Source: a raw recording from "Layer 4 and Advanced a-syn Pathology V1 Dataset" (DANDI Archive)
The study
Alpha-synuclein preformed fibrils, which seed Lewy-like aggregates, were injected into mouse primary visual cortex (V1), and neuronal calcium was imaged there in vivo: Scnn1a-Cre:GCaMP8s mice at 3-6 months for layer 4, and Thy1-jRGECO1a mice at an advanced stage. The file does not say whether this mouse received fibrils or was a control.

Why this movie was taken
It is one of many runs collected to follow V1 activity, and was not chosen for its content. It is a two-photon run in a live mouse 3 months after injection, labelled DG (read as drifting gratings); stimulus times are not stored. GCaMP8s, mainly in layer 4 excitatory neurons, brightens when they fire; it does not label aggregates. Left: fluorescence, fixed contrast. Right: same field, dF/F above each pixel's 30th percentile in this clip, black 0% to white +90%; falls below baseline are not shown, speckle is noise and embossed edges are tissue motion. The clip covers 0-59.6 s, 150 frames 0.4 s apart, each averaging 4 raw frames (10 Hz; raw frames 693-1292 of 1500), so fast events are blurred. Frames were rigidly aligned, smoothed and downsized; bleaching was not corrected. Spatial scale is not recorded.

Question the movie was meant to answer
How does calcium activity in these V1 neurons vary across the field and over time during a visual stimulation run?

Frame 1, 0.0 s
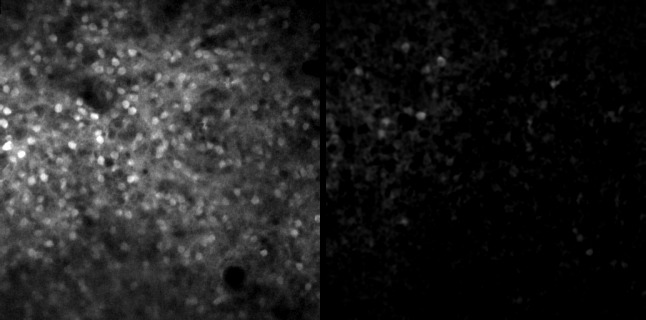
The field is a living sheet of mouse primary visual cortex, where GCaMP8s reports calcium entering mainly layer 4 excitatory neurons as they fire. In healthy V1, these cells receive visual input from the thalamus, excite one another locally and pass the signal to other layers. Many V1 neurons prefer certain grating orientations, so drifting gratings should recruit different subsets in turn, with inhibition keeping responses sparse. The study asks whether seeded alpha-synuclein pathology disturbs this activity, but neither aggregates nor this mouse's treatment can be read here.

Scores of small, rounded cell bodies sit in a diffusely fluorescent neuropil of dendrites and axons, and the round dark gaps are probably blood vessels crossing the plane. Resting fluorescence is strongest on one side and fades toward the margins; indicator expression, a tilted or curved layer, or uneven optics could explain this as well as activity.

At this moment the network is mostly near baseline. Only a handful of scattered somata have clearly raised calcium, most of them in the brighter half, while their neighbours stay dark and the neuropil is only faintly elevated there. That fits sparse firing by individual cells rather than a population-wide event, though without stimulus times it could be either evoked or spontaneous.

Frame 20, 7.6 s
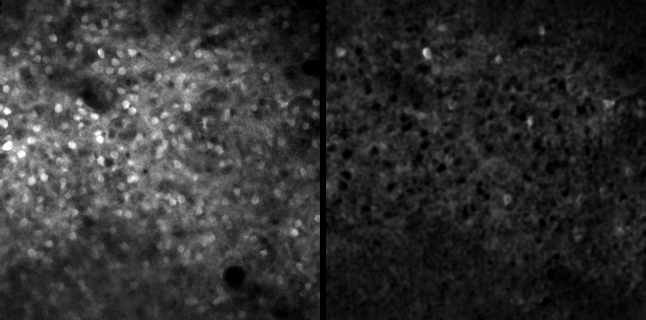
The network stays sparse at first, apart from a weak shared rise at 4.4 s, then calcium climbs through the neuropil from 7.2 to 7.6 s. One soma active at the start is bright again at 5.2 s, while other cells are bright only at 4.0 or 7.6 s, so small, changing subsets are firing.

By 7.6 s the mesh of dendrites and axons is about 13% brighter across most of the field, having been below baseline at 6.4 s. Many cell bodies look like dark holes, yet nearly all are slightly above their own baseline; they gain less in proportion than the processes around them. The cell pattern stays sharp and in place, which argues against a focus shift. A shared volley of synaptic input and axonal firing, from a grating or an arousal change, fits best: in mouse V1 layer 2/3, neuropil follows gratings more reliably than nearby somata do (PMC5519560). Inhibition may keep most somata quiet, but nothing here reports it.

Separately, a branched cell with processes appears near the margin at 5.2 s and is still elevated at 7.6 s. Two other irregular profiles stay bright for seconds, though one has faded by 7.6 s. These may be neurons with in-plane dendrites; their identity is uncertain.

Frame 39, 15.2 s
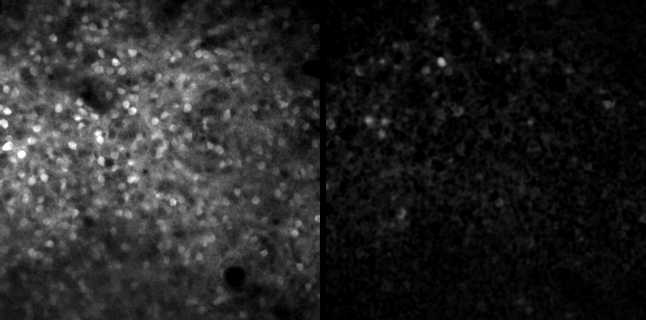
The network fires one small set of cells while calcium in the surrounding neuropil repeatedly surges. The 7.6 s rise is gone by 8.4 s, returns at 10.0-11.2 s (about 9%), peaks near 14% at 11.6-12.0 s, falls below baseline at 12.8-13.2 s and reaches about 15% at 14.0 s. The tissue slips sideways at 11.6-12.0 and 14.0 s, embossing the cells, but slippage cannot brighten the whole field, and the focal plane holds. Repeated volleys of shared input are therefore the best reading.

The clearest firing is cellular. One soma near the large vessel, unremarkable at 11.2 s, climbs within the 11.6-12.0 s surge, stays the brightest in the field through 14.0 s while the neuropil falls and rises again, and has dimmed by 15.2 s, probably reflecting a train of spikes that then stopped or slowed. Three closely spaced somata brighten in the same surge and remain raised at 15.2 s, perhaps through shared input or tuning. The soma that led at 7.6 s is quiet by 8.8 s.

The branched cell at the margin recovers at 10.0-11.2 s, then weakens; another branched profile peaks at 8.8 s and fades over seconds.

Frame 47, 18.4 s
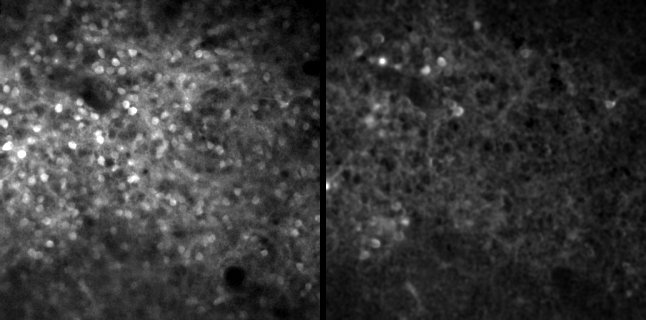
The network moves from a quiet spell into a second strong field-wide rise, and a few cells start before it. Two somata near the leader of 12.8-14.0 s are climbing by 17.2 s, while the neuropil is still close to baseline, and are strongly bright at 18.0 s. That lead suggests real spiking, perhaps from tuned or earlier input, that a shared neuropil signal cannot explain. The former leader fades until 17.6 s, then recovers by 18.4 s.

Calcium leaps through the dendrites and axons between 17.6 and 18.0 s and reaches about 18% above baseline at 18.4 s. Many somata again look like dark holes, but almost all have gained some signal and simply lag their surroundings in proportion. A local patch of neuropil with several somata near one margin rises more steeply than the rest at 18.4 s, so recruitment is uneven. This fits another volley of synaptic input, possibly visual or arousal-related.

The tissue stays in the same focal plane throughout, so the thin processes that become visible at 18.4 s are probably dendrites or axons filling with calcium. At 16.4 s a branched profile brightens while the neuropil is low and is nearly gone 0.8 s later; it may have fired briefly.

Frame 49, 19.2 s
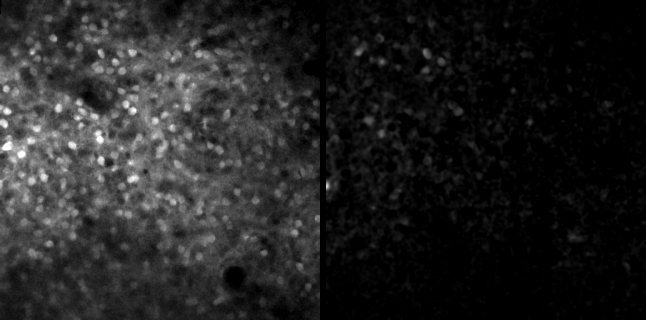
The shared rise collapses within 0.8 s: calcium in the dendrites and axons falls sharply by 18.8 s and is near baseline across most of the field at 19.2 s, with a faint residue in the brighter half. If this was a volley of input, it has ended; GCaMP8s is fast enough to follow calcium being pumped out of fine processes once firing stops.

Several somata outlast the neuropil. The two early starters fade but remain raised at 19.2 s, while a nearby cell is brighter at 18.8 s than at 18.4 s and another becomes clearer only at 19.2 s. Slower clearance from larger cell bodies could explain the first pair, but the late risers probably fired on their own schedule. The earlier leader dims steadily.

The marginal patch falls in step with the rest of the field, and its brightest soma fades over the same 0.8 s. The cell pattern has not moved or changed focus, so the patch probably was a more strongly driven piece of the network whose input has now stopped.

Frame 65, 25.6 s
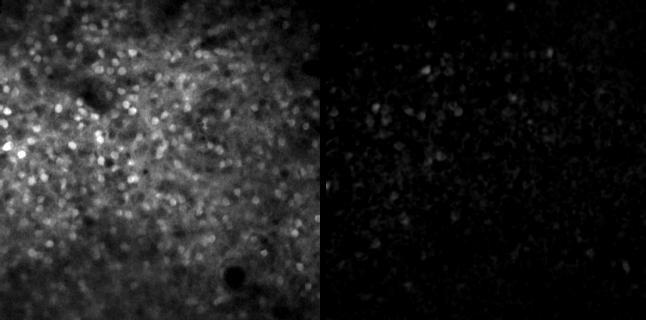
The network has another strong shared rise at 21.2-22.0 s, then a weaker one at 24.8-25.2 s, with single cells taking turns around them. Calcium in the dendrites and axons stays about 12-14% above baseline for three successive frames, and by 22.0 s without sideways displacement, so tissue motion cannot account for it. Shared synaptic input is more likely. A soma and the branched cell in the dimmer half brighten with it and fade by 23.2-23.6 s.

One soma in the brighter half, only faintly raised at 22.4 s, is the brightest there at 23.6 s while the neuropil is near baseline, stays raised through 25.2 s and has dimmed by 25.6 s. A spike train followed by calcium clearance would explain this, and a field-wide input or focus signal would not.

The two early starters of 17.2 s fade to near the level of their surroundings by 20.4 s. A neighbour, the cell that led at 7.6 s, brightens at 22.0 s; then one of the early starters itself rises abruptly at 24.0 s, with the neuropil low, and remains raised at 25.6 s. Such staggered firing suggests partly separate drive even among adjacent cells, perhaps from different tuning. In the dimmer half, another branched profile is bright at 20.0-21.2 s and gone by 23.2 s.

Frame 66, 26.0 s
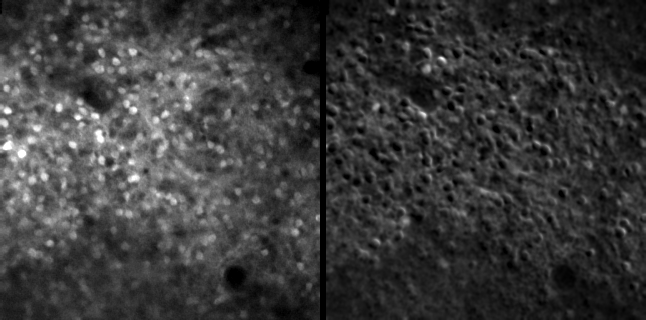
Calcium rises across the dendrites and axons just as the brain itself slips sideways. Within 0.4 s the neuropil goes from near baseline to about 20% above it, the strongest shared rise so far, fading toward the margin of the dimmer side. Most somata look like dark holes with a bright rim on the same side, the signature of tissue displacement, so those rims are not firing cells. Sideways motion moves light without adding it, yet the whole field brightens and the cell bodies gain some signal too, while the cells remain in the same focal plane. A shared synaptic volley is therefore the likeliest source of the rise. If the animal moved, arousal could link both: in other mouse V1 work, locomotion raises activity in layers 2/3 and 4 during visual stimulation (PMC5030095). Behaviour is not available here.

A few profiles already active at 25.6 s, including a soma in the brighter half and another near the large vessel, remain filled rather than merely rimmed. Those cells probably still hold raised calcium from earlier firing, but no newly recruited soma can be identified securely.

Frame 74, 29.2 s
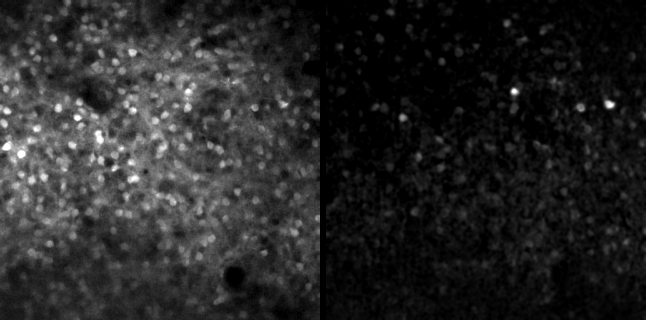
The network passes through a disturbed episode in which the tissue truly leaves focus, then surges again before returning to sparse firing. From 26.4 to 27.6 s cell bodies blur and many drop below their own baseline while the surrounding neuropil stays raised, as a shift of the focal plane would produce. A soma near the large vessel that becomes brightest at 26.4 s could therefore have fired or moved into the plane. The rise weakens by 28.0 s as the cells sharpen.

At 28.4 s calcium jumps to about 17% above baseline across most of the field, with focus largely restored and nearly every soma gaining signal, then falls to 10% at 28.8 s and further by 29.2 s. A fresh volley of shared input fits this second peak, though sideways slippage accompanies it.

Individual firing is clearest afterward. One soma near that vessel is bright at 28.0-28.4 s and has dimmed by 28.8 s. Two somata in the dimmer half, one already raised at 28.0 s, are strongly bright by 28.4 s and remain so at 29.2 s as the neuropil sinks, while a third between them strengthens. They probably fired spike trains from shared or tuned input, while most neighbours stayed quiet.

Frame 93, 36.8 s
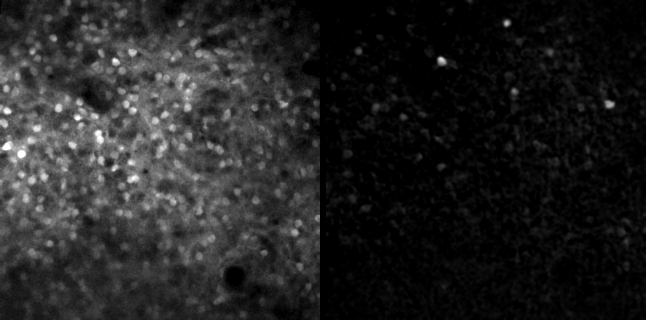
The network keeps a few cells firing in prolonged or repeated bouts, while shared calcium rises come and go around them at 30.8, 33.2, 34.0-34.4 and 36.4 s. Of the three dimmer-half somata active at 29.2 s, the middle one peaks at 30.0-30.4 s and is nearly at baseline by 34.4 s. The outermost stays raised but weakens unevenly, and the innermost sinks by 32.8 s, then is strongly bright again from 33.2 to 34.8 s. Such divergence suggests renewed spike trains with separate drive, rather than one shared response decaying.

Another soma, nearer the margin, is bright again by 30.8 s and brightest at 34.4-35.6 s. Both it and the innermost cell stay bright at 35.6 s, when the neuropil sits below baseline, so field-wide brightening cannot explain them. By 36.8 s both have dimmed, and a soma near the large vessel, unremarkable at 35.6 s, has become the brightest from 36.4 s, probably by firing.

The strongest shared rise, about 13% at 34.0-34.4 s, carries embossed edges from tissue motion, but cell bodies gain signal too, so shared input is a likely contributor; it ebbs by 35.6 s. A branched profile flickers on at 30.0-30.8 s, off at 31.2-31.6 s and on again by 32.0 s, through renewed firing or slight movement.

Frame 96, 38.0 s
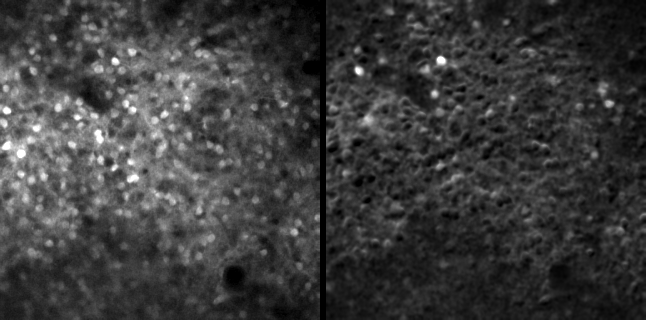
The network swings from a very quiet moment into its strongest shared rise so far, with a visible spatial order. At 37.2 s the neuropil falls below baseline, leaving few raised somata. By 37.6 s calcium signal climbs through the dendrites and axons around and beyond the large vessel, while roughly half the field stays at baseline; by 38.0 s most of the field is raised, by about 21%. Synaptic input reaching one part of cortex earlier could produce this order. It appears in one frame only, and its boundary runs nearly along the image lines, so line-by-line scanning may contribute. Focus is a weaker explanation: where the neuropil rises at 37.6 s almost every soma gains signal as well, and the cells stay in plane. The displacement edges at 38.0 s show sideways slippage, which cannot brighten the field by itself.

Firing is most likely in a few filled somata. One on the far side of the vessel, inconspicuous at 37.2 s, is strongly bright at 37.6 s and stays so, and another at the vessel edge appears with it. The 36.8 s leader dims at 37.2 s, then recovers to become one of the brightest at 38.0 s, probably through renewed spiking. Its close neighbour also begins to climb at 37.6 s. Their onset with the neuropil suggests common drive.

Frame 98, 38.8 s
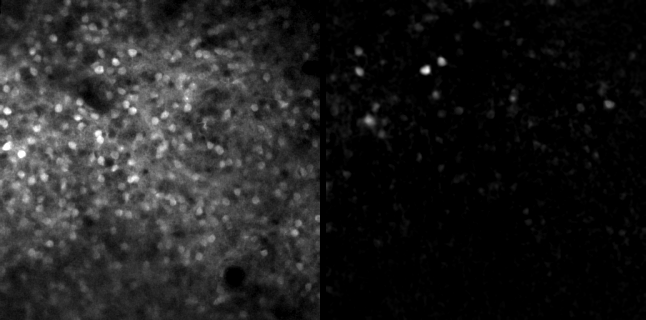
The shared rise collapses within 0.8 s, leaving a few firing cells around the large vessel. Calcium signal in the dendrites and axons is down to about 8% above baseline by 38.4 s and at or below baseline almost everywhere by 38.8 s. The displacement edges vanish too as the tissue slides back, but the cells were in the same focal plane before and after, so settling explains the lost edges better than the lost light. An ended volley of input, with calcium then cleared from fine processes, is the better account.

The surviving somata strengthen the case for real spiking at 38.0 s: the far-side cell and the earlier leader remain bright, though dimming, as calcium is probably cleared after their bursts. Most tellingly, the leader's close neighbour, only modestly above its surroundings at 38.0 s, is strongly bright by 38.4 s and the brightest in the field at 38.8 s. Its rise against a falling neuropil points to its own spike train, perhaps from different tuning or delayed local excitation. The vessel-edge cell fades, while a diffuse profile farther away stays raised.

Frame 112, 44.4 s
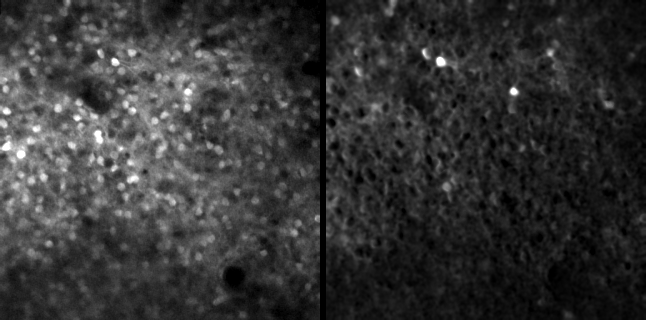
The network spends most of this interval in sparse firing, with adjacent cells taking turns and only weak shared rises, before a strong one at 44.4 s. The two somata left bright near the large vessel have dimmed by 39.6 s, probably as calcium was cleared. One of them strengthens again from 40.4 to a second peak at 42.0 s, beside a different neighbour that appears at 40.8 s and peaks at 41.6 s; both are faint by 43.6 s. The earlier leader, inconspicuous at 43.6 s, is again among the brightest at 44.4 s. Such separate timing points to partly independent drive.

The most secure burst is in a soma farther from the vessel. It goes from modestly raised at 42.4 s to the brightest in the field by 43.2-43.6 s while the neuropil is near or below baseline, so shared input or focus cannot explain it.

At 44.4 s dendrites and axons brighten by about 15% across the field. A few crescents show tissue displacement, but nearly every soma gains signal and the cells remain in plane, so a synaptic volley is the likelier source. The filled leader and a soma on the vessel's far side switch on together with it, probably by firing.

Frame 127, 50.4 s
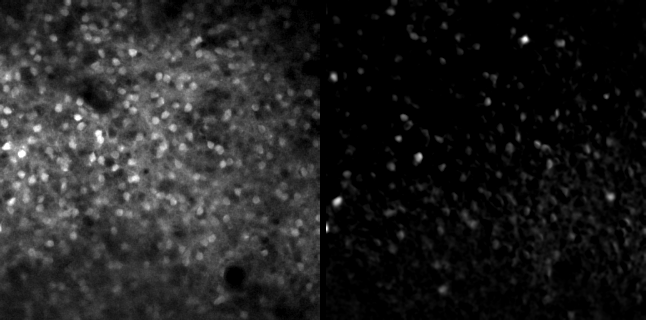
The network passes through several seconds of strong, fluctuating shared signal, then falls quiet while its active cells change over. Calcium signal in the dendrites and axons dips at 46.0 s, peaks near 25% above baseline at 47.2 s, the strongest rise so far, stays high until 49.6 s and drops below baseline across most of the field at 50.4 s. At the peak most somata gain signal as well, which a focus shift alone would not give, so shared input probably drives it.

Focus does change here, however. The plane shifts briefly at 44.8 and 46.8-47.6 s, when a few somata flash up together, and shifts again from about 49.2 s. At 50.4 s, with the neuropil low, some cell bodies stand above their old baseline and others below it, as expected if a slightly different layer of cells is now in view.

Real firing probably underlies the separate courses of filled cells. The leader stays bright through 48.4 s but is gone by 49.6 s. Two somata on the vessel's other side brighten, dip at 46.0-46.4 s and return by 47.2 s, perhaps through shared drive. Another, nearer the margin, is faint at 48.4 s, strongly bright at 49.6 s and still raised at 50.4 s; firing or the new plane could explain it.

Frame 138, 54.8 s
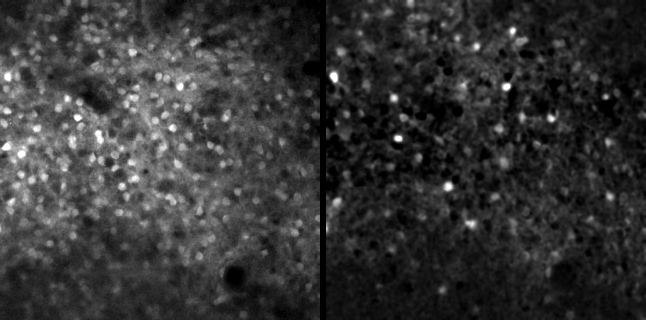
The network keeps individual cells firing through three shared rises, at 51.2, 53.6 and 54.8 s, with some cells bursting repeatedly and others building up slowly. Calcium signal climbs through the dendrites and axons at 51.2 s, is below baseline across most of the field at 52.8 s, lifts by about 11% at 53.6 s, dips at 54.0 s and reaches about 16% at 54.8 s. The cells remain in one focal plane through these swings, and the margin vessel looks darker only because the tissue around it brightens. Repeated synaptic volleys are therefore more likely than focus shifts. The somata left as dark holes mostly lie near the large vessel and had already dimmed when the plane changed.

One soma below the large vessel is bright at 51.2 s, almost at baseline by 52.8 s, then strongly bright 0.4 s later and still so at 54.0 s while the neuropil is low. A second spike train probably drove that recovery. A cell farther from the vessel builds unevenly from 52.8 to 54.8 s, as calcium would during sustained spiking, and a margin soma brightens sharply at 53.6 s. Both coincide with the 53.6 s rise but hold through the 54.0 s dip, so they are not just neuropil. Another soma, modest at 54.0 s, is strongly bright at 54.8 s, perhaps through common input. Cells active at 50.4 s meanwhile fade.

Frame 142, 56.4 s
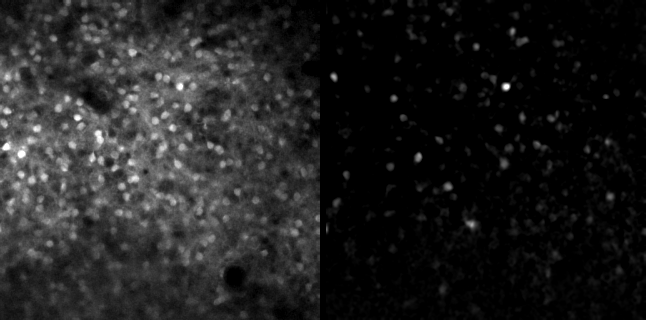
The network's shared rise drains away over about 1.6 s, more gradually than the earlier 0.8 s collapses, and the active cells decline at different rates. Calcium signal in the dendrites and axons weakens by 55.6 s and is at or below baseline across most of the field by 56.4 s. The focal plane does not change over this fall, so waning input with calcium clearance is the simplest cause. Somata that seem to emerge as the neuropil falls probably stand out only because their surroundings have dimmed.

The filled cells show separate time courses. One soma below the large vessel fades steadily and is almost gone by 56.4 s, as expected after its spikes stop. A neighbour farther from the vessel drops quickly by 55.2 s, then more slowly, perhaps through some continued firing. The margin soma holds until 56.0 s before dimming, while one in the brighter half stays strongly bright throughout, suggesting sustained spiking. Another soma below the vessel strengthens modestly by 56.0 s against the falling neuropil, probably through weak firing.

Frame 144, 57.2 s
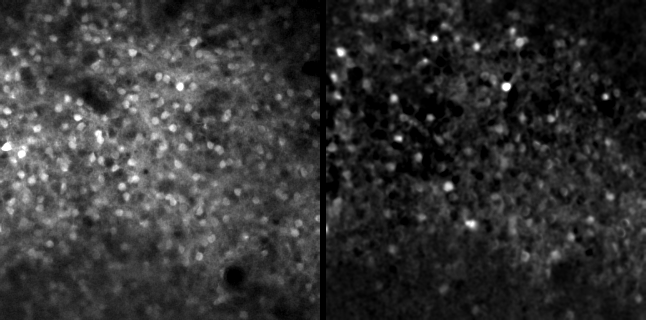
The network leaves its quiet state for another shared rise. Calcium signal in the dendrites and axons lifts only slightly by 56.8 s, then is about 15% above baseline by 57.2 s, most evenly in the dimmer half, while many somata around and beyond the large vessel look like dark holes. The cells neither slip nor change focus between these frames, and the vessel at the margin looks darker only against brighter tissue. A volley of synaptic input, perhaps visual or linked to arousal, is therefore the best explanation. Most cell bodies gain some signal with it; the holes are mainly cells that had already dimmed with the earlier change of plane.

The brighter-half soma stays strongly bright before and during the rise, the best evidence here for sustained spiking. Two somata below the large vessel, already raised at 56.4 s, brighten further, probably through renewed firing. Several small somata, two of them near one margin, appear abruptly at 57.2 s. With the plane steady, common drive is more likely than movement into focus; one of them had also brightened at 10.4-10.8 s.

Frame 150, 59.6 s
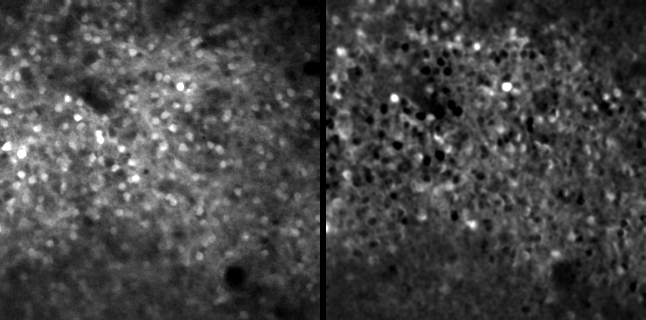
The network stays in a raised, fluctuating state for about two seconds, then ends the clip in its strongest shared rise. Calcium signal in the dendrites and axons eases to about 9% by 57.6 s, returns to 14-15% at 58.0 and 59.2 s, and jumps to about 29% above baseline across most of the field 0.4 s later. Slight sideways slippage accompanies that jump, but cell bodies gain as much light as the processes around them and only a few lie below baseline, so a large volley of shared input is more likely than a focus shift.

A soma well below the large vessel strengthens by 57.6 s, remains bright with slight dimming at 59.2 s, then stands out little from the bright neuropil at 59.6 s. It keeps most of its raised signal, so ordinary calcium clearance and the brighter surroundings can explain the apparent loss.

The brighter-half soma and one beside the vessel stay strongly bright throughout, the latter having intensified since 57.2 s; sustained or repeated spiking is likely. Among the small somata that appeared at 57.2 s, at least one fades by 58.0 s while another persists, suggesting separate causes or firing durations.

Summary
GCaMP8s reports calcium entering mainly layer 4 excitatory neurons of V1 as they fire. These cells integrate thalamic and local input, while inhibition normally helps keep firing sparse. Here, most somata stay close to their own baseline while small, changing subsets brighten strongly. Two somata begin before the shared rise at 18.0-18.4 s. Neighbours diverge at 28.8-36.8 s, one cell bursts at 43.2-43.6 s while the neuropil is low, and others brighten repeatedly or stay raised for seconds at 52.8-59.6 s.

Over this, calcium signal in the dendrites and axons surges across much of the field by about 13-29%, notably at 7.6, 11.6, 14.0, 18.4, 21.2-22.0, 26.0, 28.4, 34.0, 38.0, 44.4, 47.2, 54.8, 57.2 and 59.6 s, sometimes collapsing within 0.8 s. At most peaks nearly every soma also gains signal, just less in proportion, so the dark holes are neither inhibited nor usually out of focus. Synaptic volleys explain these surges better than motion. True focus shifts occur at 26.4-27.6, 44.8 and 46.8-47.6 s, and a lasting one from about 49 s. The movie shows no aggregates and cannot reveal treatment or disease effects.

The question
The movie answers this partly. Activity varies strongly from cell to cell: isolated somata are raised at 0.0 and 19.2 s, a few are strongly bright at 36.8 s, and different ones lead at 50.4 and 59.6 s. Their bouts last from under a second to several seconds, and adjacent cells often follow separate courses. Shared activity recurs every few seconds and is broad, though not uniform. More somata are strongly bright after 44 s, but the lasting change of plane brought different cells into view, so this cannot be read simply as more firing. Resting brightness differences between regions are not activity either. Without stimulus times, neither visual responses nor tuning can be assigned, and 0.4 s averaging hides individual spikes.

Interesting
1. Neighbouring somata take turns (28.8-36.8 s, 38.0-38.8 s). This could reflect the mixed tuning of neighbours in mouse V1, which is only weakly clustered (PMC4974656), or independent spontaneous firing. I am fairly sure of the separate timing, unsure of the cause. Neuropil-corrected traces aligned to repeated gratings would test it.

2. Shared rises recur, some with sideways slippage (26.0, 38.0 s) and some without (7.6, 18.4, 57.2 s). Gratings or arousal could drive them. In two other gratings runs of this study, one from this mouse, the rises repeat every 4.0 s, and in a spontaneous run from another mouse they do not; here the spacing is irregular, with only a weak 3-4 s rhythm. I am fairly confident of a neural contribution, unsure of its trigger. Stimulus times, running and pupil records, and a calcium-independent red marker would separate these.

3. Many somata in the brighter half are bright at rest. As a group, the brightest measurable ones fluctuate about as much, in proportion, as dimmer neighbours, which favours higher indicator expression over raised resting calcium or ill health, tentatively. Checking for indicator-filled nuclei, measuring calcium by fluorescence lifetime, and later staining for phosphorylated alpha-synuclein would help.

